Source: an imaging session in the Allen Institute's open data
# Walking recruits nearly all the inhibitory cells of upper visual cortex, and sprinting divides them

Halfway through an hour of training, this mouse all but gave up its task and began to sprint, at times faster than a metre per second. That exposed something a walking mouse would have hidden. At a walk, 95% of the inhibitory neurons recorded in its visual cortex were more active than at rest. At a sprint their average stayed the same, but its make-up changed: 44% climbed further, while 24% sank back towards their resting level. The cells that sank were already acting as a group before the first sprint.

The second surprise was visual. Nearly half of the cells preferred the same one of eight photographs, although it evoked one of the smallest responses at onset. Its advantage built up over seconds and was carried through the blank gaps between flashes.

## The circuit and the experiment

Inhibitory neurons control when and where the excitatory cells of cortex can respond. Other work has sorted them into families. Parvalbumin (PV) cells inhibit cell bodies, and somatostatin (SST) cells inhibit dendrites. VIP cells mainly inhibit SST cells, which inhibit them in return. Neurogliaform cells, common in layer 1, spread slow inhibition over the tips of dendrites. In this four-month-old male mouse, all the families were targeted with the same calcium indicator, jGCaMP8s, so any family name attached to a result below is a guess.

A two-photon microscope followed eight planes in a 400 µm wide column of primary visual cortex, about 11 times a second. The planes lay 26 to 292 µm deep, spanning layer 1 and layer 2/3. They held 508 cells, counting only once the 49 that appeared in two planes. Activity is given as ΔF/F, the percentage by which a cell's fluorescence exceeds its baseline.

The head-fixed mouse ran freely on a disc. A photograph flashed for a quarter of a second, followed by half a second of grey. It repeated until another replaced it, and a prompt lick after the change earned water. This was the training stage in which photographs are introduced. In the first half of the session the mouse walked at a median 19 cm/s and caught 54 of 91 changes (59%), while licking at 15% of comparable repeats. In the second half it caught 12 of 135 (9%) and spent 30% of its time above 60 cm/s.

Fluorescence rose within a tenth of a second of each flash throughout the hour. Repeated flashes brightened 92% of the cells and dimmed 2%. Much of this signal was shared with the neuropil, the mesh of fibres around the cell bodies; discounting the neuropil in full, a harsh test, leaves 72% brightened and 9% dimmed. In the typical cell, the identity of the picture accounted for 14% of the variation from one flash to the next, and locomotion for 12%, judged on stretches of data set aside for testing. Licks and rewards added almost nothing.

## 1. Walking raises activity and strengthens the response to repeated pictures

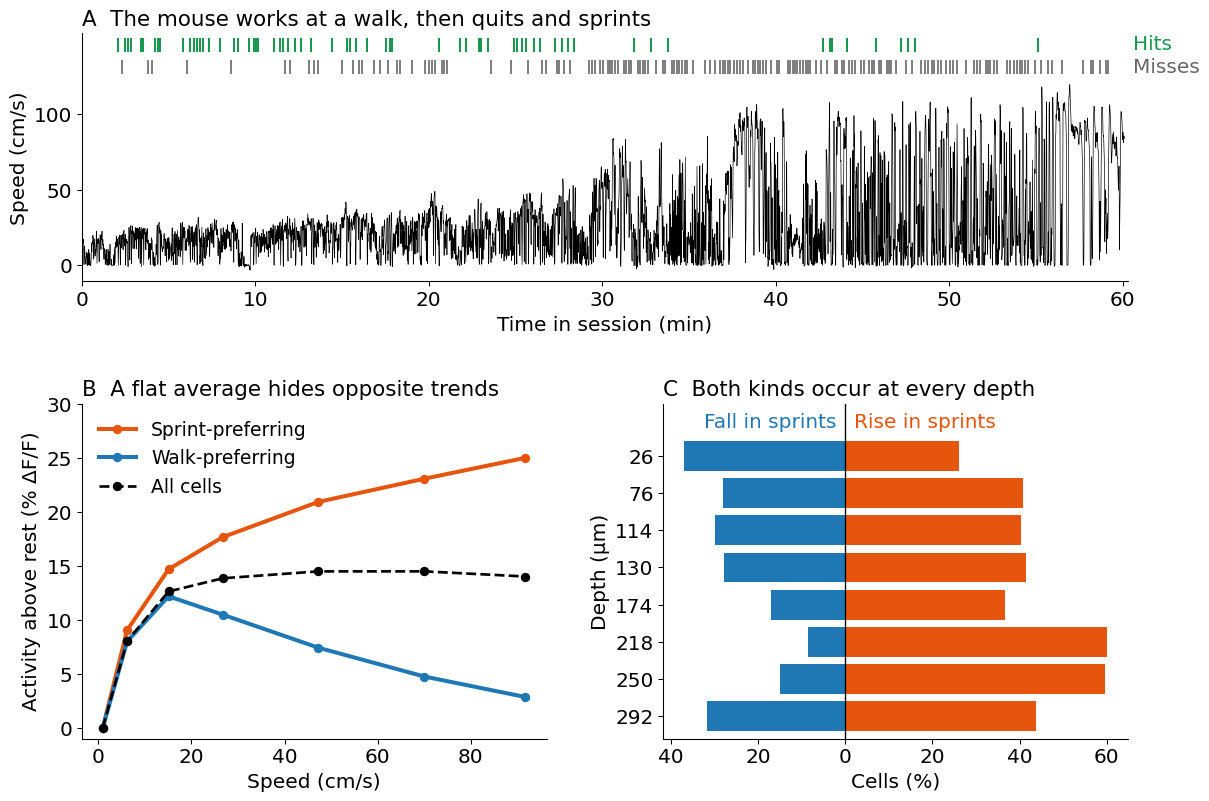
*Speed and task outcomes (A). Activity against speed, with cells sorted on one part of the data and measured on another (B). Cells that change significantly between walking and sprinting (C).*

Of the 508 cells, 482 were more active during walking (10 to 35 cm/s) than at rest, and only four were less active. Rest here means pauses of a few seconds. The average rise was 13% ΔF/F, and more than half of it had arrived by 6 cm/s. Walking also changed how the cells answered the screen. A repeated flash raised them by 0.9% ΔF/F in the stationary mouse and by 4.1% in the walking mouse. In sprints the response fell back to 2.9%.

This agrees with reports that locomotion activates PV, SST and VIP cells together when there is something to see (Pakan et al., 2016). It does not fit the simplest disinhibition scheme, in which running excites VIP cells and they silence SST cells, because almost no cell here was silenced. Probably movement increases the excitation reaching the whole local network, and inhibition rises to match. The early plateau resembles the cholinergic input to visual cortex, which signals whether a mouse is moving better than how fast (Yogesh and Keller, 2024).

## 2. Sprinting changes which cells are most active

Between 27 and 92 cm/s the population average stayed at 14% ΔF/F above rest. Beneath that plateau, 224 cells were significantly more active in sprints (above 60 cm/s) than in walks, and 124 were less active. Both speeds were compared within the second half of the session, so the difference does not simply reflect the mouse quitting the task. Many of those walks were brief. When each pace had been held for about four seconds, the two sides were more even, at roughly a third of the cells each.

Clear walk-preferring cells peaked at 12% ΔF/F above rest near 15 cm/s and kept only 3% at top speed. Clear sprint-preferring cells climbed from 15% to 25% over the same range. Each cell's preference repeated closely in separate stretches of the recording (correlation 0.90). Preferences formed a continuum, and the two names describe its ends.

Walk-preferring cells made up 37% of the top plane, in layer 1, 30% of the upper four planes together and only 13% between 174 and 250 µm. Their share returned to 32% in the deepest plane, so there was no simple gradient. Their decline took seconds, perhaps partly because calcium clears slowly. In 15 of 16 long sprints they were lower after about eight seconds than at the start, whereas they held their level through long walks.

A sprinting mouse shakes its brain, but a shift of focus is an unlikely explanation. It should brighten a cell in one plane and dim it in the next. Instead, the 43 cells visible in two planes 16 µm apart changed alike in both (correlation 0.90). The neuropil barely dimmed around the falling cells. Nor had the mouse stopped seeing: activity patterns from the first half still identified the picture on more than 99% of repeats during sprints.

One observation argues against a purely motor account. The fall ranged from 2% to 15% ΔF/F depending on which picture was showing, so a change in gaze or pupil could contribute. My guess is that two influences compete. Movement excites nearly all the cells, and the cells that keep gaining with speed then inhibit the others. SST cells, which are known to inhibit VIP and layer 1 cells, could play that part.

## 3. The walk-preferring cells were a group before the sprints began

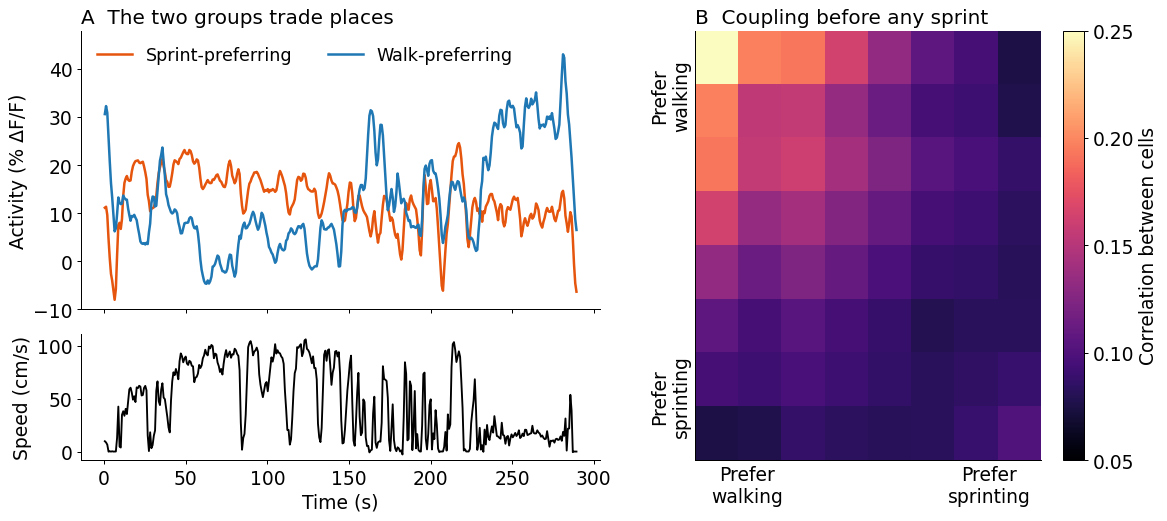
*A chosen five minutes of sprinting and walking, with picture effects removed (A). Shared fluctuations in the first half of the session, with cells ranked by their speed preference in the second half (B).*

Inhibitory cells fluctuated together even after pictures, speed, licking and slow drift were accounted for. The average pair had a correlation of 0.11. One common fluctuation carried 15% of the remaining variance and moved 94% of the cells in the same direction. It spanned the column, with correlations easing only from 0.12 for cells within 50 µm of each other horizontally to 0.09 for cells more than 300 µm apart.

The cells did not share in it equally. In the first half hour, before any sprint, pairs that would later prefer walking had a correlation of 0.19. Future sprint-preferring pairs reached only 0.08, and mixed pairs 0.09. In the upper four planes, walk-preferring pairs reached 0.24. None of 500 random groups drawn from the same depths was as coherent as the real one. The contrast held for pairs in different planes and after allowing for measurement noise. Removing everything each cell shared with its surrounding neuropil shrank the correlations but kept the contrast, at 0.07 against 0.02.

The walk-preferring cells thus form an ensemble whose fluorescence swells and subsides over about three seconds. The sprint-preferring cells are much more loosely tied. Other work finds that an inhibitory cell's molecular type predicts both its dependence on brain state and its correlations with other cells (Bugeon et al., 2022), so the ensemble may be a set of related types. It is tightest near the surface, which suggests VIP and layer 1 cells following a common arousal signal. Arousal was not measured independently here.

## 4. One photograph is favoured by half of the cells

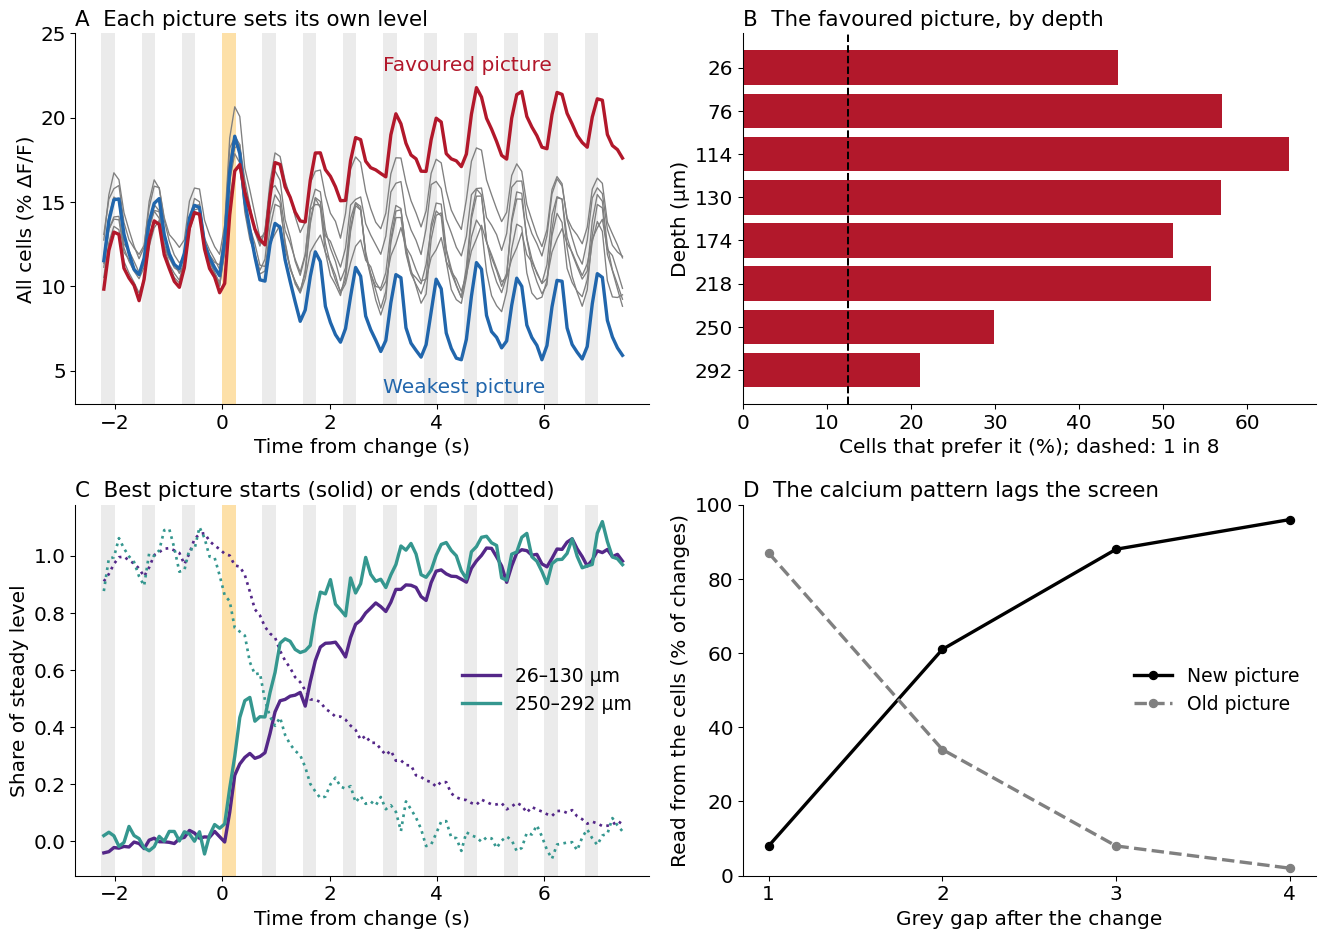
*Mean activity after a change to each picture; shading marks flashes (A). Preference for the favoured picture (B). Build-up and decay of each cell's own best picture, chosen on separate trials (C). Which picture the population pattern indicates after a change (D).*

Each picture drove the population to its own sustained level. With running accounted for, one picture held the cells at 19% ΔF/F, against an average of 12% for the other seven and 7.5% for the weakest. Swapping the weakest picture for the favoured one therefore moved the population almost as much as going from rest to a walk. All 30 appearances of the favoured picture exceeded the median level of the others.

It was the best picture for 244 cells (48%). Shared fluctuations alone, with picture labels displaced in time, typically gave a leading picture 27% of the cells and matched the real share in 1.5% of tries. The bias depended on depth, covering 57% of cells between 76 and 218 µm and 26% in the two deepest planes. It appeared in both halves of the session but weakened during sprints, when a second picture drew level. The neuropil shared the preference, but the effect was four times larger in the cell bodies.

This picture did not win by striking hard. Its onset response was the second smallest of the eight, both when it first appeared and when it repeated. The cells simply fell back less afterwards. In the neuropil, which follows activity faster, its advantage shrank when the picture came on and grew again during the grey gap.

VIP cells are known to favour weak, low-contrast stimuli and to be suppressed by strong ones (Millman et al., 2020). A picture that is faint over this patch of the visual field might release such cells from inhibition. Alternatively, its disappearance might be the effective stimulus. The photographs were not available for inspection, so both ideas are guesses, and another patch of cortex might favour another picture.

## 5. Calcium holds the previous picture for seconds, longest near the surface

When a cell's best picture began, its fluorescence climbed like a staircase, one step per flash. Cells in the upper 130 µm reached 22% of their final level during the first flash cycle and passed 90% on the sixth. Cells in the two deepest planes reached 35% on the first and 90% on the fourth. When the picture was replaced, its trace faded with a time constant of about 2.5 seconds in the upper cells and 1.3 seconds in the deep ones.

The population therefore carried the picture through the blanks. Activity in the last fifth of a second of grey identified a repeating picture 99% of the time, where chance is 12.5%. In the gap after a change, the pattern still indicated the old picture on 87% of occasions. The new one took over in the second gap.

This looks like the memory that the task requires, but the evidence favours a simpler cause. Cells that were slow to follow pictures were also slow to follow running (rank correlation 0.55) and slow in their unexplained fluctuations. The neuropil lost the old picture sooner than the cell bodies did. Estimated firing dropped within about one flash, although that estimate itself assumes a slow calcium decay. Most of the persistence is probably calcium clearing slowly from cell bodies, at rates that may differ between cell types. The session does not show that these cells keep firing to remember a picture.

## 6. The cells signal a change whether or not the mouse reports it

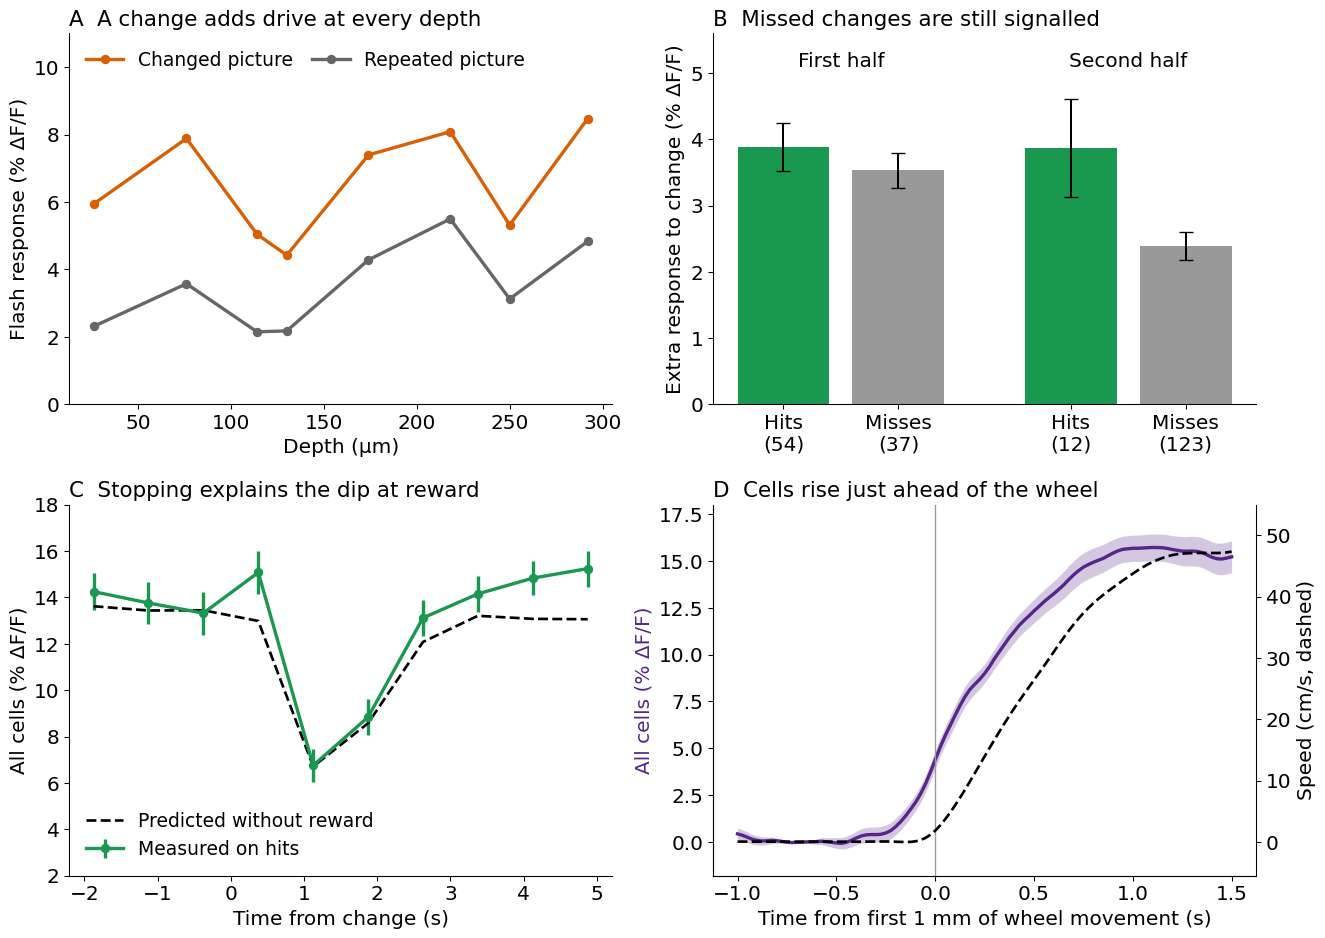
*Responses to changed and repeated pictures (A). The extra response to a change, allowing for running (B). Activity on rewarded trials, against a prediction from running and pictures (C). Activity around 45 starts from rest (D). Error bars and band show standard errors.*

A changed picture raised the population by 6.6% ΔF/F in its first 0.3 seconds, against 3.5% for the preceding repeat. The response was significantly larger in 274 cells (54%) and smaller in one; with all neuropil signal discounted, it was still larger in about a third. Single flashes could be classed as change or repeat with 82% accuracy. The contrast was sharpest in the top plane, where changes evoked 2.6 times the repeat response, compared with 1.5 to 1.8 times at 174 µm and below. That gradient arose mainly because shallow cells answered repeats weakly. The absolute increment had no steady trend with depth.

While the mouse was working, the increment was 3.9% ΔF/F on hits and 3.5% on misses, and the pattern across cells predicted the outcome no better than chance. Many of those misses were probably noticed. The walking mouse halved its speed on 19 of 36 missed changes, against 6% of repeats, and often licked too late.

After the mouse quit, the increment on misses shrank to 2.4%. The 12 late hits still produced 3.9%, but they are too few to separate engagement from elapsed time, and chance licking alone would have yielded about nine. The likeliest basis of the signal is adaptation: inputs carrying the repeated picture weaken, and a new picture recruits fresh ones.

In extensively trained mice, familiar pictures suppress VIP cells while novel pictures drive them (Garrett et al., 2020). The scarcity of flash-suppressed cells here would fit a circuit that does not yet treat these pictures as thoroughly familiar, although light from the neuropil could hide some suppression. One session cannot test that.

## 7. Around actions, the cells follow the legs

Reward was followed by a broad dip in activity. In the two seconds or so after a hit, 371 cells fell and only 12 rose, and the average dropped by 5.7% ΔF/F. But the mouse stopped to drink, and the effects of running and pictures, measured away from rewards, predicted a drop of 5.8%. Stops without any licking produced a dip at least as deep. Reward is known to excite most VIP cells during auditory learning (Szadai et al., 2022). Here only a few dozen cells stayed above the prediction, and a similar number fell below it, so stopping outweighed any immediate reward signal. Three to five seconds after the change, however, the population overshot the prediction by about 2% ΔF/F, possibly a late effect of reward.

Licks made without a change had no excitatory build-up. Over the second before 216 such licks, the mouse slowed from 18 to 6 cm/s. Just before the lick, 73 cells had declined and three had risen. Activity before a change did not reliably predict a hit once slow trends in performance were allowed for.

The cells rose with the first step, or just ahead of it. In 45 starts from rest, the population began to rise 0.1 to 0.2 seconds before the disc had moved a millimetre, and had completed 28% of its rise by that moment. But the disc was already creeping. Against its first fifth of a millimetre, the lead was about one imaging frame, which a shift of posture could explain. A motor-related input could supply so prompt a push, and so might acetylcholine: cholinergic axons lagged the start of running in one study (Yogesh and Keller, 2024) but preceded it in another (Reimer et al., 2016).

## What this column suggests

In this one mouse, the activity of inhibitory cells depended about equally on what was shown and how the animal moved, and very little on whether it answered correctly. The population average concealed the most distinctive behaviour: from a walk to a full sprint it barely changed while one set of cells fell and another rose. If those sets contact different targets, speed would redirect inhibition within the circuit. Testing that requires the molecular identity of the walk-preferring ensemble and a record of the eyes during sprints.

